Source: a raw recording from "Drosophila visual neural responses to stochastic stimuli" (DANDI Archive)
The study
The authors image neurons of the motion-detection circuit in the optic lobe of living fruit flies during visual stimulation. They alter ion channel expression in single cell types to ask how the timing of excitatory and inhibitory inputs sets the speed tuning of direction-selective T4 and T5 cells.

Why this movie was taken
It is one of many recordings, collected to compare visual responses of manipulated and control neurons. This female carries RNAi against the calcium channel cacophony in Mi4, an inhibitory medulla input to T4; other files show Mi4 controls. Two-photon imaging (930 nm) of Mi4 with GCaMP6f (brighter when calcium rises); one grey fluorescence panel. The clip is an excerpt (raw frames 4707-5486 of 11577), 4 frames averaged into each, 195 frames about 0.31 s apart, 0-59.69 s at the stated 13 Hz (a series header says 3 Hz, taken to be an error). Averaging hides fast changes. Contrast is fixed; 1 px smoothing; frames appear already motion-corrected, so jumps or black margins may remain; bleaching is uncorrected. Stripes or uniform flicker are probably stray stimulus light. Stimulus identity and timing, scale and orientation are not recorded; no structures are labelled.

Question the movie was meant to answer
Does the fluorescence of Mi4 neurons change during this minute of the session, and if so where, when and how?

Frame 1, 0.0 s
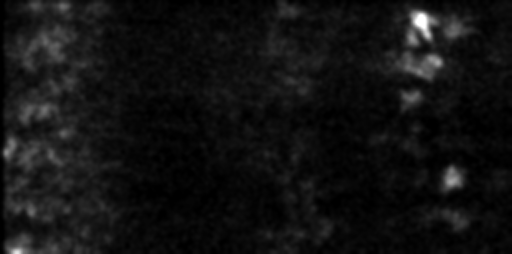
Mi4 cells are GABAergic neurons of the fly medulla, known from other work to repeat roughly once per visual column. Each runs a thin neurite across the layers, with arbors in distal layers and in M8–M10. In M10 it inhibits T4 dendrites on one side of their receptive field. Mi4 depolarises to brightening, slowly and persistently, so its delayed inhibition helps set which motion directions and speeds T4 prefers. Here RNAi targets cacophony, the pore-forming subunit of the Cav2-type calcium channel that supports transmitter release and can also shape voltage responses. GCaMP6f therefore reports calcium, not voltage, in cells whose own calcium entry may be reduced.

In this opening frame, Mi4 calcium signal is concentrated in a row of compact, irregular patches, probably arbors or terminals of individual columns, though some could be cell bodies. A broader, dimmer mottled band lies across a nearly dark zone, with a very faint strip between; these are perhaps other Mi4 layers, but which is distal is unknown. Neighbouring patches differ greatly in brightness, one far outshining the rest. That may reflect resting calcium, indicator expression or focal depth, so one frame cannot separate activity from rest; this is only the baseline for later comparison.

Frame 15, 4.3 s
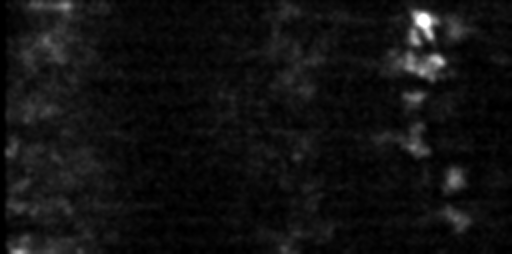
Mi4 calcium in the compact patches falls and then climbs again, and the climb begins just as the visual stimulus probably changes. The brightest patch dims until about 1.5–2.2 s and stays low until 3.4 s, then nearly doubles and saturates by 4.3 s; the cluster beside it jumps at 4.3 s. Fine stripes, probably stray stimulus light, appear across the unlabelled zone at about 3.1–3.4 s, so the rise follows within a second. That order fits a visually driven calcium rise. A faint patch further along the row, barely above background until 3.7 s, roughly quadruples its signal above background between 3.4 and 4.3 s, and the small patch between them dips by about a third and recovers. Unequal sizes and delays could mean that columns sample different parts of the visual field.

The broad mottled band does the opposite, losing about 30% of its signal after the stripes begin. It could be another Mi4 layer, or other columns, inhibited by the same stimulus. The tissue also shifts around 2–4 s, however, so arbors moving into or out of focus could add to both changes.

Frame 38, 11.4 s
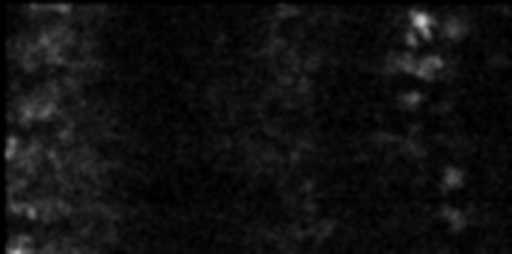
Mi4 calcium decays on different schedules in different columns, some during the stimulus and some only after it. The faint patch has lost about three quarters of its rise by 6.5–6.8 s while the stripes of stray stimulus light continue, so this column's response is transient, whether through adaptation or because the stimulus left its receptive field. The brightest patch instead stays near saturation throughout. The stripes stop at about 8.3 s. The cluster, which had dipped and peaked again at 8.0 s, then falls within about a second, whereas the brightest patch fades irregularly over the next three seconds. GCaMP6f typically decays within about a second, so the fast fall fits calcium entry ending with the stimulus, and the slow one suggests entry outlasting it.

The broad mottled band stays low while the stripes last, then recovers from 8.6 to 11.4 s. Recovery from inhibition would explain this timing simply. A focus shift that happened to accompany the stimulus cannot be excluded, but it would not readily make one patch fade seconds before its neighbours.

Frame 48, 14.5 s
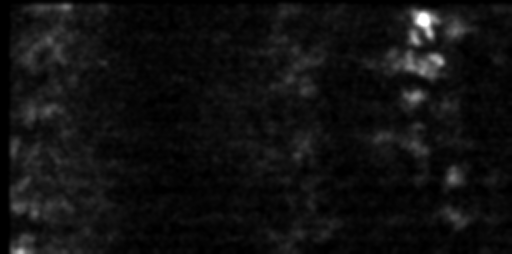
Mi4 calcium rises a second time, again just after the stripes of stray stimulus light return, so the earlier increase was not a one-off. The brightest patch and cluster are weakest at about 12.3–13.2 s. The stripes come back at 13.2–13.5 s, and both structures then climb, faster after 13.8 s, with the brightest patch saturating at 14.5 s, ten seconds after its first rise. The small patch brightens about one and a half times, and the faint patch and the arbor beside it reappear from 13.5 s. Rises this closely tied to the stimulus change suggest a shared visual drive reaching several columns.

The broad mottled band again dims as the patches brighten, by about a quarter by 14.8 s. Opposite responses to one stimulus would give this, and the cluster keeps the same arbor pattern at trough and peak, which argues against a simple loss of focus. The tissue does shift a little around 11–15 s, so movement may still alter the sizes of these changes.

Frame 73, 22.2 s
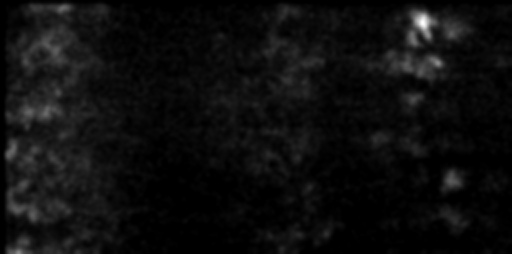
Mi4 calcium in the compact patches stays high while the stimulus stripes last and falls after they stop, at column-specific speeds. The stripes end at about 18.2–18.5 s. The faint patch, which had built up to a peak near 17.5 s, loses most of its signal by 18.8 s. The cluster weakens over 18.2–19.1 s and the small patch reaches a low by 19.7 s. The brightest patch stays near saturation, so further rises there would be hidden, until about 18.8 s and then fades. The isolated patch further along had strengthened during the stimulus, about one and a half times its 14.5 s level; it declines only slowly, to near that level by 22.2 s. The prompt falls fit calcium entry ending with the stimulus; the slower ones suggest that some columns stay depolarised longer.

The broad mottled band is at its lowest around 16–18 s and recovers from 18.5 s, with one segment more than doubling by 22.2 s. That timing again fits release from inhibition when the stimulus changes. The spot at the band's edge, brightest at 18.5 s, probably reflects tissue sliding into view, because the margin retreats then, so movement still contributes locally.

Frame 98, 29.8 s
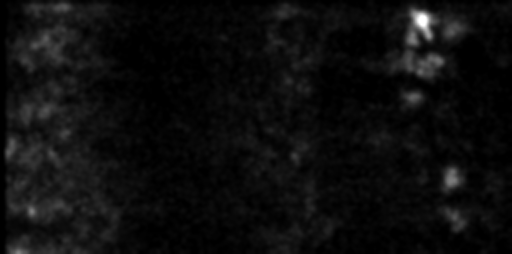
Mi4 calcium rises a third time with the return of the stimulus stripes, so a repeating visual drive is now the best explanation for the cycle. The stripes reappear at 23.4 s, when the brightest patch is at its dip, and it saturates again by 24.6 s. The cluster is high at 24.0–24.6 s, dips sharply for half a second, and is high again at 26.2 s, so the drive within one stimulus period is not steady. The isolated patch strengthens until about 27.4–27.7 s. The faint pair weakens from about 27.4 s, and the part nearer the row nearly vanishes just after the stripes stop at about 28.4 s, while the brightest patch stays high to 29.8 s. Columns thus differ in how long their calcium outlasts the stimulus.

The broad mottled band peaks at about 23.4–23.7 s, drops by about a quarter within a second, stays low through 28.3 s and recovers from 28.6 s, mirroring the stimulus. Stimulus-linked inhibition in these arbors would produce this directly. Movement through focus on the same schedule remains possible, and saturation may hide a late fall in the brightest patch.

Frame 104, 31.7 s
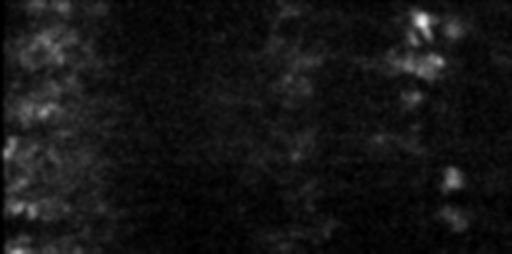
Mi4 calcium in the brightest patch now falls, about two seconds after the stimulus stripes disappeared. The patch is still near saturation at 30.2 s but fades gradually to 31.7 s, when only its core stays bright. Its neighbouring cluster does not follow: it regains signal from its 29.8 s level, then eases only slightly. The isolated patch further along weakens a little. With no stimulus change visible inside this interval, the spread suggests that columns leave the shared drive at different rates, perhaps because some stay depolarised longer.

The broad mottled band holds its recovered level, with one segment a little brighter at 31.7 s. The whole field, including the unlabelled zone, flickers in these frames and is roughly twice as bright in that zone at 31.7 s as at 30.8 s, probably from stray stimulus light. Much of the band's extra brightness there, and of any new faint spot, is therefore not calcium. The arbor fragment at its edge strengthens at 30.5–30.8 s as the margin opens, so it may simply have moved into view.

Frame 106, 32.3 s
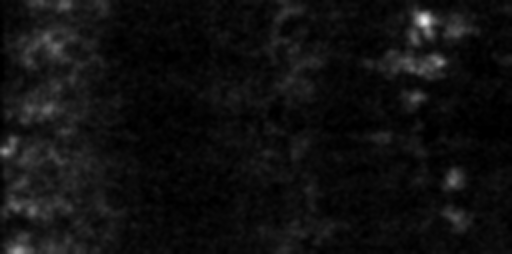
Mi4 calcium in the broad mottled band falls only modestly over these 0.6 s; about half of the apparent drop is stray light. The unlabelled zone darkens by nearly half between 31.7 and 32.0 s, as expected if whole-field stimulus flicker had lifted the 31.7 s frame, and the paired spots partly fade with it. Once that shared background is discounted, the band loses roughly 15%, and its brightest segment returns to about the level it had before 31.7 s. This is a brief fluctuation rather than the end of the band's recovery. The arbor fragment at the edge fluctuates as the margin moves, so it says little about calcium.

The compact patches show no matching rise. The brightest patch wavers without a clear trend, the cluster loses about a fifth of its signal and the isolated patch weakens too, continuing the slow decline after the stimulus. The two sets of arbors therefore need not oppose each other from moment to moment; their opposition is clearer over the seconds-long stimulus phases.

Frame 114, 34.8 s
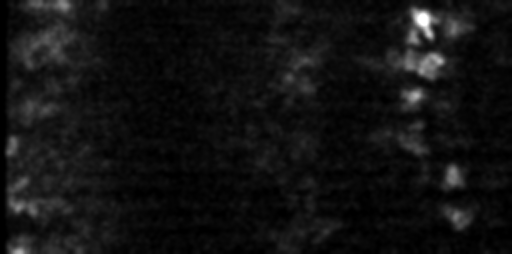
Mi4 calcium starts a fourth rise, once more with the return of the stimulus stripes, ten seconds after the previous one. The compact patches sink to a low at about 33.2 s; the stripes reappear at 33.5 s, and the patches recover slightly by 33.8 s and climb faster to 34.8 s, when the brightest saturates. The cluster and the small patch roughly double, the isolated patch follows, and the faint pair reappears from 34.2 s. Four rises each starting within about a second of the stimulus change make random drift an unlikely cause and point to a shared visual drive.

The cluster does not brighten uniformly: its compact end gains most while its elongated side changes little, so the branches may belong to differently driven cells. The broad mottled band loses about a fifth of its signal after 33.5 s, while one part of the faint intermediate strip brightens with the patches. Strip and patches thus respond with the same sign and the band with the opposite one. The margin also shifts, so a stimulus that made the fly move could add to these changes.

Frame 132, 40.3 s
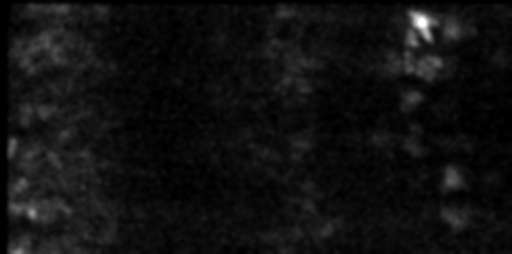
Mi4 calcium stays high in the compact patches until the stimulus stripes stop at about 38.5 s, then leaves them at very different speeds. The small patch dips by 36.6 s but recovers, while the faint pair and the isolated patch strengthen and hold. Within about a second of the stripes ending, the faint pair loses two thirds of its signal and is nearly gone by 40.3 s, about as fast as GCaMP6f allows, so its calcium entry probably stops with the stimulus. The cluster takes about a second and a half to reach its low. The brightest patch stays near saturation for a further second and a half and only then declines, so its calcium outlasts the drive, although saturation could hide an earlier fall. The faint pair also faded before the brightest patch in the third cycle, which suggests a stable difference between columns.

The broad mottled band is lowest around 37.5–38.5 s and starts to recover at 38.8 s, as the faint pair begins to fall. This shared turning point fits excitation of one set of arbors and inhibition of another by one stimulus. The larger margin shift comes later, near 40.3 s, and so does not explain it.

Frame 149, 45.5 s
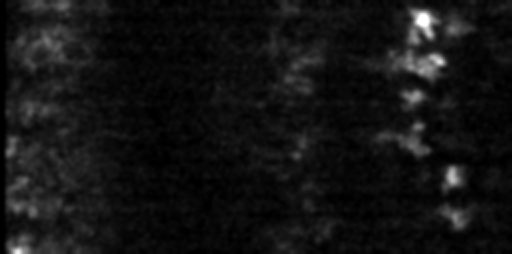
Mi4 calcium starts a fifth rise, again ten seconds after the last and again with the stimulus stripes, so the compact patches are following a regular visual schedule. After a small rebound near 41 s they sink to a low near 43.1 s, when the faint pair is almost lost. Stripes cross even the unlabelled zone from 43.7 s, and the brightest patch saturates by 44.6 s, while the cluster, small patch and isolated patch are still strengthening at 45.5 s. The faint pair changes most for its baseline, rising several-fold to a clear arbor with a side process.

The unlabelled zone is no brighter on average with stripes than without; its slower uniform flicker is replaced by fine banding within single frames. The stimulus therefore probably changed its temporal or spatial pattern rather than its mean brightness, and the rise is not simply a response to a lighter screen. The banding itself is far too weak to create the patch increase.

Parts of the intermediate strip rise with the patches, while the broad band, which had recovered between stimuli, dims after 43.7 s. That repeats the split between excited and suppressed arbors.

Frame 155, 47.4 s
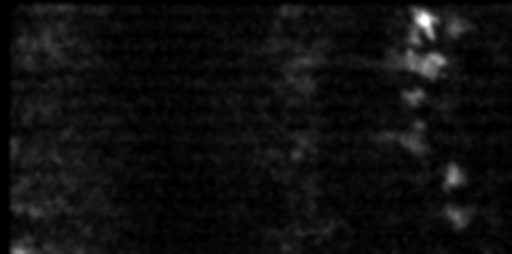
Mi4 calcium peaks at about 46.2 s and then eases although the stimulus stripes continue, so part of the response adapts or the stimulus moves off some receptive fields. The isolated patch, after its strongest rise so far, loses about half its signal by 47.4 s. The faint pair falls by roughly a third and its side process thins, and the cluster eases last. The brightest patch stays saturated at its core. The early loss is therefore not confined to the weakest column.

Part of the intermediate strip is clearest at 46.2–46.5 s, and a faint thread runs from the cluster toward it, most visibly at 46.8 s. The thread is probably an Mi4 neurite, so both places may be arbors of the same columnar cell, which would help explain why they rise together.

At 47.4 s the cluster, isolated patch, strip and broad band are all dimmer. For the band this continues a fall under way since 46.5 s, now to its lowest level so far. The tissue also makes one of its largest shifts here, at 46.5–47.4 s, so some of the shared dimming may be movement.

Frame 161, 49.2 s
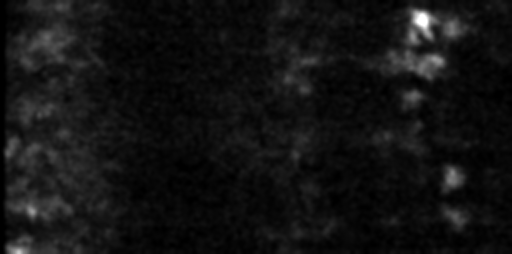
Mi4 calcium leaves the fifth high phase as the stimulus stripes stop, at about 48.6 s, and one column at a time. The faint pair holds until the last striped frames, then loses about half its signal by 49.2 s, ten seconds after its sharp loss in the fourth cycle and at the same moment relative to the stimulus. The small patch eases after 48.6 s and the isolated patch softens slightly, while the brightest patch stays saturated. The pair's calcium therefore tracks the stimulus closely, whereas the brightest patch holds its signal beyond it, which could reflect differences in input strength or in how long each column stays depolarised.

The broad mottled band steps up by about a quarter at 48.9–49.2 s, just as the faint pair falls, with no large margin shift at that moment. Release from inhibition would explain a step tied to the end of the stimulus better than slow drift does. The neurite from the cluster toward the intermediate strip remains faintly visible, and the elongated side of the cluster changes little.

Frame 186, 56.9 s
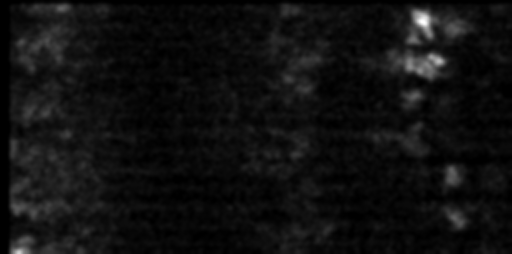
Mi4 calcium passes through its sixth trough and rises again as the stimulus stripes return, so the cycle persists without obvious weakening. The brightest patch and cluster decline slowly to their lowest at about 53.8 s. The stripes reappear then, and by 54.5 s both have about doubled; the small patch, the isolated patch and the faint pair rise in the same half-second. The part of the pair nearer the row stays close to background until 53.8 s, while its side process flares briefly at 53.2–53.5 s, before the main rise. By 56.9 s the small and isolated patches have lost half their peak although the stripes continue, and the brightest patch has eased from its 55.4 s peak, whereas the cluster stays high. Columns thus adapt unequally to an ongoing drive.

The patch beside the brightest is unusually strong during the earlier part of the trough, dips at 53.8 s, rises with the others and fades by 56.9 s, so it carries some calcium between stimuli. The broad mottled band, strong up to 53.8 s, loses about a third by 56.9 s. The margin shifts only after the patches have risen, so this rise is hard to assign to movement.

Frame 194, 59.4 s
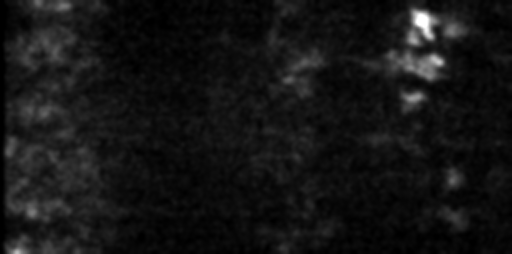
Mi4 calcium leaves the sixth high phase as the stimulus stripes stop, at about 58.8–59.1 s, and the faint pair again goes first. It holds until 58.5 s, is about halved by 59.1 s and almost gone at 59.4 s, ten seconds after its previous loss. The small patch brightens from 57.2 to 58.5 s and stays bright, so its easing at 56.9 s was not the start of its final decline. The brightest patch remains saturated beyond the stimulus, and the isolated patch peaks near 58.2–58.5 s before softening.

As the faint pair falls, the broad mottled band strengthens, and the neurite from the cluster toward the intermediate strip becomes clear along with the strip's arbor. The band's recovery fits release from inhibition when the stimulus changes; the sharper neurite could be movement into focus.

Over this minute Mi4 fluorescence has cycled every ten seconds, high in the patches and low in the band while the stripes are present. A visual stimulus switching about every five seconds is therefore the likeliest cause. What it showed is unknown, movement on the same schedule could add to the changes, and no effect of cacophony RNAi can be judged from this recording alone.

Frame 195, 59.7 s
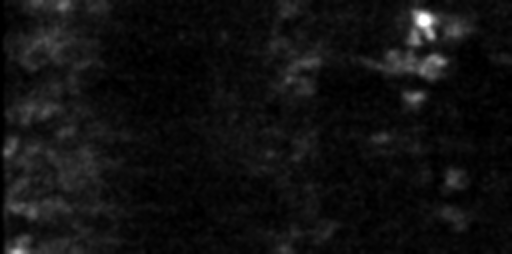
Mi4 calcium seems to be easing further after the sixth stimulus phase, now in the stronger columns too, though 0.3 s is too short to call this a settled decline. The small patch and the cluster lose about a quarter of their signal, and the brightest patch stays saturated only in its core while its side branch weakens. The isolated patch changes little. The stimulus stripes ended just under a second earlier, and the unlabelled zone also darkens slightly here, but far too little to account for these losses. Falling calcium entry could produce them, since GCaMP6f can lose visible signal in a few tenths of a second.

The shape changes leave room for movement as well. The cluster's compact end now resembles a rim around a dimmer centre, and the neurite leaving its other side sharpens although the cluster fades. A small spot also reappears where the faint pair had almost gone. A slight shift through focus would expose different parts of the same arbors, so this single step does not separate calcium decay from tissue movement. The broad mottled band shows no opposite rise and is slightly weaker.

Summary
Mi4 neurons are columnar GABAergic medulla cells that supply T4 dendrites (PMC5435463); in other work they depolarise to light increments. Here GCaMP6f reports calcium in a row of compact patches, probably arbors, a faint intermediate strip and a broad mottled band, perhaps different layers of the same cell type.

Fluorescence followed a ten-second cycle matching a change in the stray stimulus light. Fine stripes were present for about five seconds at a time, from near 3, 13, 23, 33.5, 43.5 and 53.5 s, and replaced by slower uniform flicker between. The patches rose within about a second of each onset, the cluster to about one and a half times, and the fainter part of the row to over twice, its level between stimuli. The band fell by about a quarter and recovered after the stripes ended. Cycles persisted without obvious weakening.

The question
Yes: Mi4 fluorescence changes repeatedly, unequally and in step with the stimulus. At 34.8 and 47.4 s the small patch, the right-hand part of the faint pair and the isolated patch are clearer than at 22.2 s, when the broad band is stronger. At 59.7 s that part of the pair is nearly gone again, just after the stripes stop.

A calcium response to the visual stimulus is the likeliest cause. Whole patches rise and the band falls across nearly its full extent, arbor shapes stay largely the same in both phases, and the sideways tissue shifts follow the cycle far less closely than brightness does. Movement in depth on the same schedule is not excluded. Mean stray light is equal in both phases, so the stimulus probably changes pattern or flicker rate rather than mean brightness; its content is unknown. The 13 Hz rate makes each phase 5.0 s, and other recordings, including two controls, show the same alternation. Those controls also contain arbors of both signs, and one other RNAi fly shows clear rises, so no effect of cacophony RNAi can be judged from these few recordings.

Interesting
First, columns end their responses differently. The faint pair usually loses most of its signal within a second of the stripes stopping (near 18.5, 28.5, 38.5, 48.5 and 59 s), while the brightest patch stays high one to two seconds longer. After the first onset the pair instead faded during the stimulus. Confidence in the order is moderate to high, but saturation hides early decline in the brightest. Receptive-field mapping with unsaturated imaging would show whether input strength or position explains it.

Second, the band and patches respond with opposite sign, the strip siding with the patches. Excitation of some arbors and inhibition of others is plausible; I am confident of the pattern, less so of its cause. A calcium-independent red reference with volumetric imaging would separate it from movement, and labelling single cells would show whether the band and patches belong to the same Mi4 neurons.

Third, a thin process from the cluster toward the intermediate strip is clear at 59.7 s, faint at 47.4 s. It probably links arbors of one Mi4 cell, with moderate confidence. Single-cell labelling would confirm this and allow calcium to be compared along one neuron, with and without cacophony RNAi.

